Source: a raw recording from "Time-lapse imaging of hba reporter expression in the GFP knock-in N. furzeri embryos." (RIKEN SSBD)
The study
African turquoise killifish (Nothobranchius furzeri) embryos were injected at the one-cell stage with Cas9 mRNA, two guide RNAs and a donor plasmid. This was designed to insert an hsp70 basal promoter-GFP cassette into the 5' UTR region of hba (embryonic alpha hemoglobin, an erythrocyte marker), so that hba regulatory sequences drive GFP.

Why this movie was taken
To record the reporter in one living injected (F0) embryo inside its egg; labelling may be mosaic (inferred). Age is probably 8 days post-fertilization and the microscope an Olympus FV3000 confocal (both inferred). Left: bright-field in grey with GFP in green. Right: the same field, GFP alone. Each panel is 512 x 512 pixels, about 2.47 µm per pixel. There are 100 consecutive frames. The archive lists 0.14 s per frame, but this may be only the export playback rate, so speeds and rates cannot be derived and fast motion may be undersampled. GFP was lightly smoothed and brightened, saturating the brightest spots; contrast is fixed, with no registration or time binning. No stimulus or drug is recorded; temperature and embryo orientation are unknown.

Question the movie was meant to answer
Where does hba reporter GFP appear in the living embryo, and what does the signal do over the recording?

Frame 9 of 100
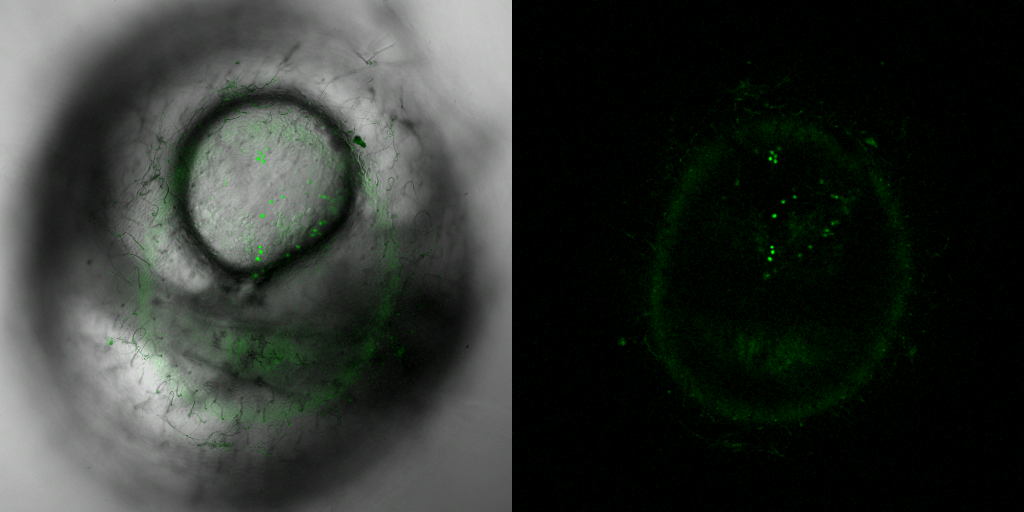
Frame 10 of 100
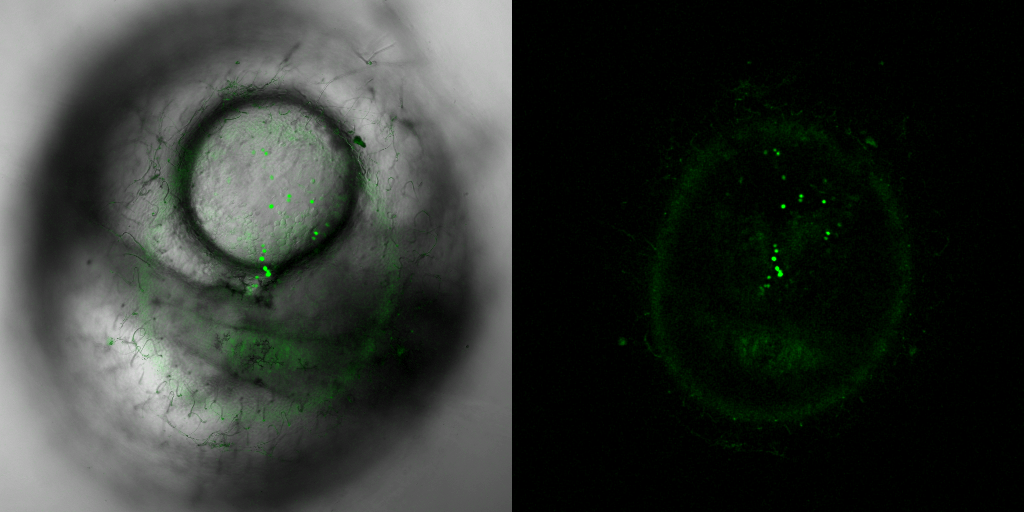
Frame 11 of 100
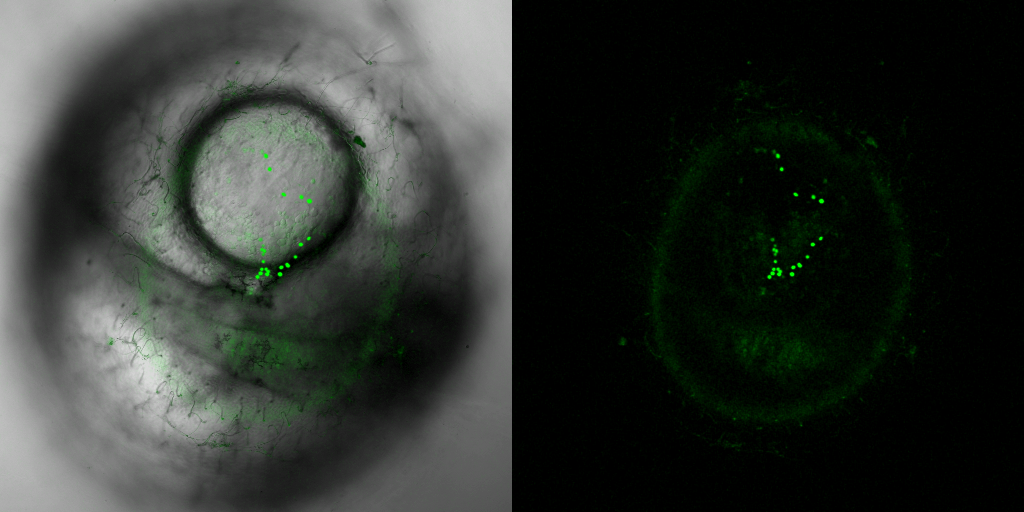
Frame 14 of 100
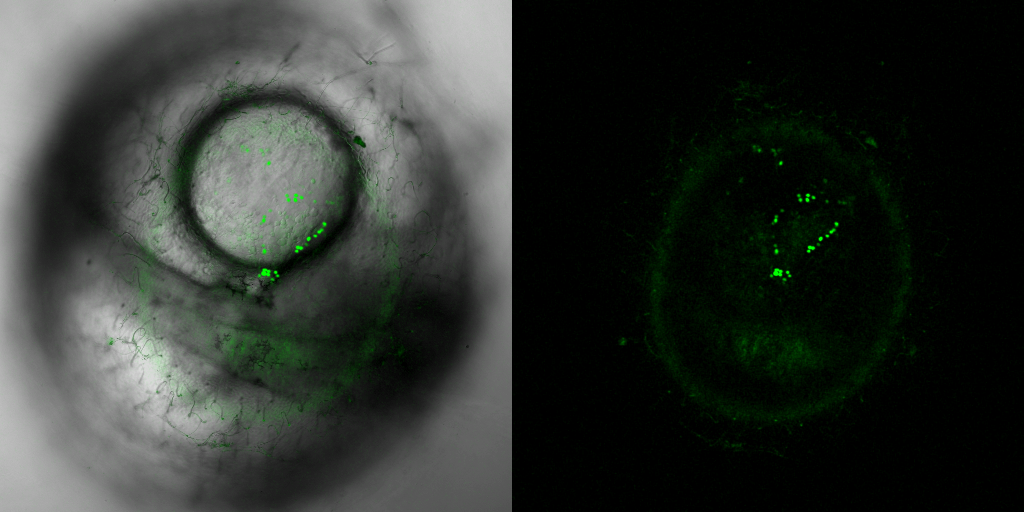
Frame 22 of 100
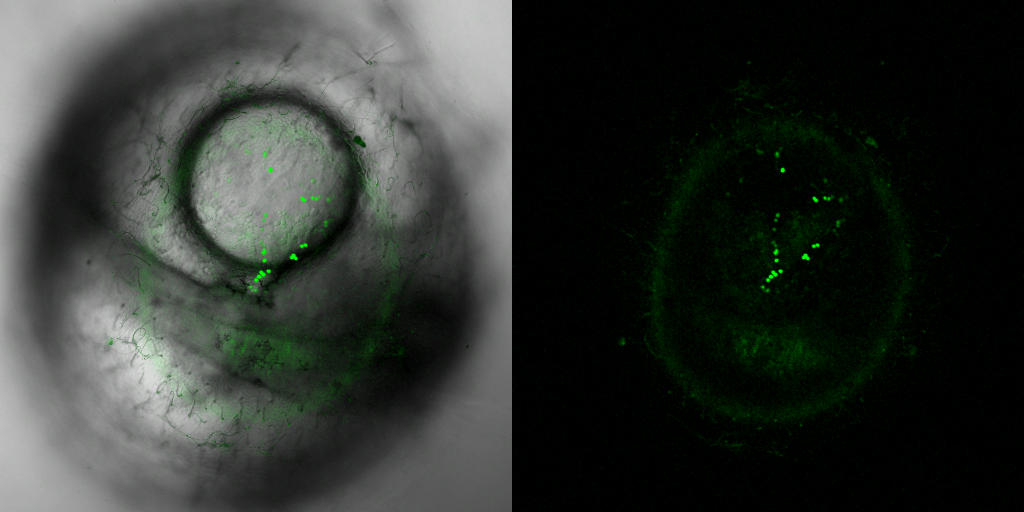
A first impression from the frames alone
Each movement may divert erythrocytes away from the arm on the deformed side and into the other. At frame 9 the droplet rim deforms along the long arm. At frame 10 the lower long arm has lost its labelled cells, while a file sits at the junction and in the short arm. At frame 97 the short-arm side deforms. The short arm is then faint or nearly empty at frames 97–98, while about a dozen cells fill the lower long arm at frame 98. In both cases the arm on the moving side empties and the other is loaded, and traffic returns within one or two frames. The inference is that the movement briefly squeezes or kinks one vessel, so the junction acts as a passive switch. There are only two events, tilt out of focus dims cells on the same side, and long-arm gaps also occur without movement (frame 46).

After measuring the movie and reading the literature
One brief erythrocyte gap, no proven vessel switch
In one killifish embryo, a vessel held almost no glowing blood cells just after one of two large movements, but neither movement showed cells switching from one vessel to the other, so that idea is not supported.

The first reader proposed that two body movements each emptied the vessel arm on the deformed side and loaded the other, as a passive switch. Two needed tests could not be run: vessel width, and flow of unlabelled blood in the lower long arm. A third came out against the claim: the paired pattern occurred in 0 of 2 large movements, although frames 47, 62, 76 and 96 meet it.

Labelled erythrocytes trace a small loop over a large droplet, probably oil (inference). Lagged correlations suggest that the lower vessel feeds both arms, and that stem and short arm feed the horizontal vessel. The lower junction is thus probably a diverging fork, where a switch could act.

The first movement was followed by a real gap. At frame 10 the lower long arm had 3.7 units against a mean of 19.7, the lowest value in the movie, and it was full again at frame 11. The imbalance between arms exceeds all 91 quiet frames, whichever outline is used. Focus had nearly recovered by frame 10; at frame 9 it had not, so that frame cannot be read as emptying. Quiet frame 46 shows a similarly long unlabelled stretch.

The other half of the switch is missing. The short arm was average at frame 10 (12.6; mean 12.3). It was somewhat high at frames 12-13, which is weak evidence for diversion. The total over all segments was low at frames 9, 10, 74 and 75, suggesting fewer visible cells rather than a transfer. Against a general fall, the total was highest at frame 98, and bright-field flow in the stem stayed ordinary at 74-75, although the horizontal vessel had its lowest value then.

The second movement does not repeat the pattern. The short arm was dim and blurred at frame 97 but above average at frame 98, when bright-field detected moving blood in its upper part. The long arm was crowded at frame 98, yet quiet frame 28 was more so, and 3 to 14 of 91 quiet frames match the imbalance. Tissue change was greatest at the lower left in both movements, though the contrast beside the two arms was as the reader described.

I conclude that one gap is real, after 1 of 2 movements in one embryo, with its cause untested. The switch is unsupported. The nearest opened result concerns erythrocyte partition in zebrafish trunk vessels, set by the cells themselves. The record and the passages read of the likely source paper do not describe the gap. A single optical plane can hide cells, so deciding would need volume imaging of many movements, with vessel walls labelled.

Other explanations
1. Passive switch at the lower fork (the reader's). About 8%. For: lagged correlations suggest a diverging fork (out to long arm, +1 frame, r = 0.28; out to short arm, +2, r = 0.37; single-lag 99% null 0.26-0.29, not adjusted for several lags); a bright file lies at the junction and in the short arm at frame 10; short-arm load is high at frames 12-13; the frame-98 long arm is crowded. Against: no short-arm gain at frame 10; the short arm is not empty at frame 98; 0 of 2 events meet the paired rule.
2. Brief fall in total inflow without choice of arm. About 30%, part of the preferred account. For: low totals at frames 9, 10, 74, 75, and the lowest bright-field flow signal in the horizontal vessel at 74-75 (1.19, lowest of 99). Against: stem flow signal at 74-75 is ordinary (2.91, rank 46); flow signals after the large movements are within the normal range; total at frame 98 is the highest; the frame-10 shortfall is concentrated in one arm.
3. Focus and displacement alone. Enough for frame 9 and for the dim short arm at frame 97; about 10% as the full account of frame 10.
4. Chance spacing of labelled cells in mosaic blood. Enough for frame 98; about 20% for frame 10, since 0 of 91 quiet frames had so unequal arms.
These overlap and do not sum to one.

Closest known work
PMC5747476 (opened in passages; nearest result): zebrafish trunk, where erythrocytes raise vessel resistance and feed back on partition among fine vessels. Same: uneven cell traffic between parallel vessels in a fish embryo. Differs: the trigger is the cells, not tissue movement. Left as new: only one brief long-arm gap after one movement, cause untested.
PMC9270483 (opened in passages): same reporter, probably same movie; no analysis of blood traffic in the passages read.
PMC7571285 (not opened; abstract): artificial network with a valve changing one channel, used to study erythrocyte partition. Same principle as the proposed switch; not in vivo.
PMC6750893 (not opened; abstract): erythrocytes balance flow at diverging brain capillary forks.
PMC10396398 (not opened; abstract): applied compression stops muscle blood flow; no selective diversion.
No paper on movement-triggered diversion in yolk vessels appeared in eight searches of openly licensed titles and abstracts.

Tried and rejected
Spot counts and intensities in seven hand-drawn segments; ranks (9); bright-field registration (6); off-vessel haze as focus check (15); regression on earlier inflow (15); straightened-vessel plots (10), too undersampled to follow single cells, and made dark at frames 9 and 97 partly by the overlaid lines; gap lengths at three thresholds (15); outline width and length varied (24); the reader's paired rule applied to all frames (24). Bright-field texture as a label-free flow signal (16, 20, 24) works in stem, horizontal and upper short arm (quiet medians 2.4-2.9 against about 1.0 off vessel), not in the lower long arm (0.64, on the dark rim), so its silence about the frame-10 gap counts for nothing. Vessel width could not be measured.

Could the raw-data handling have produced it? No projection, averaging or frame selection is recorded; all 100 frames were used. A single optical plane, saturated brightest spots, fixed contrast and an unknown interval can turn out-of-plane cells into gaps (frame 9, frame 97), but saturation cannot create the frame-10 gap.

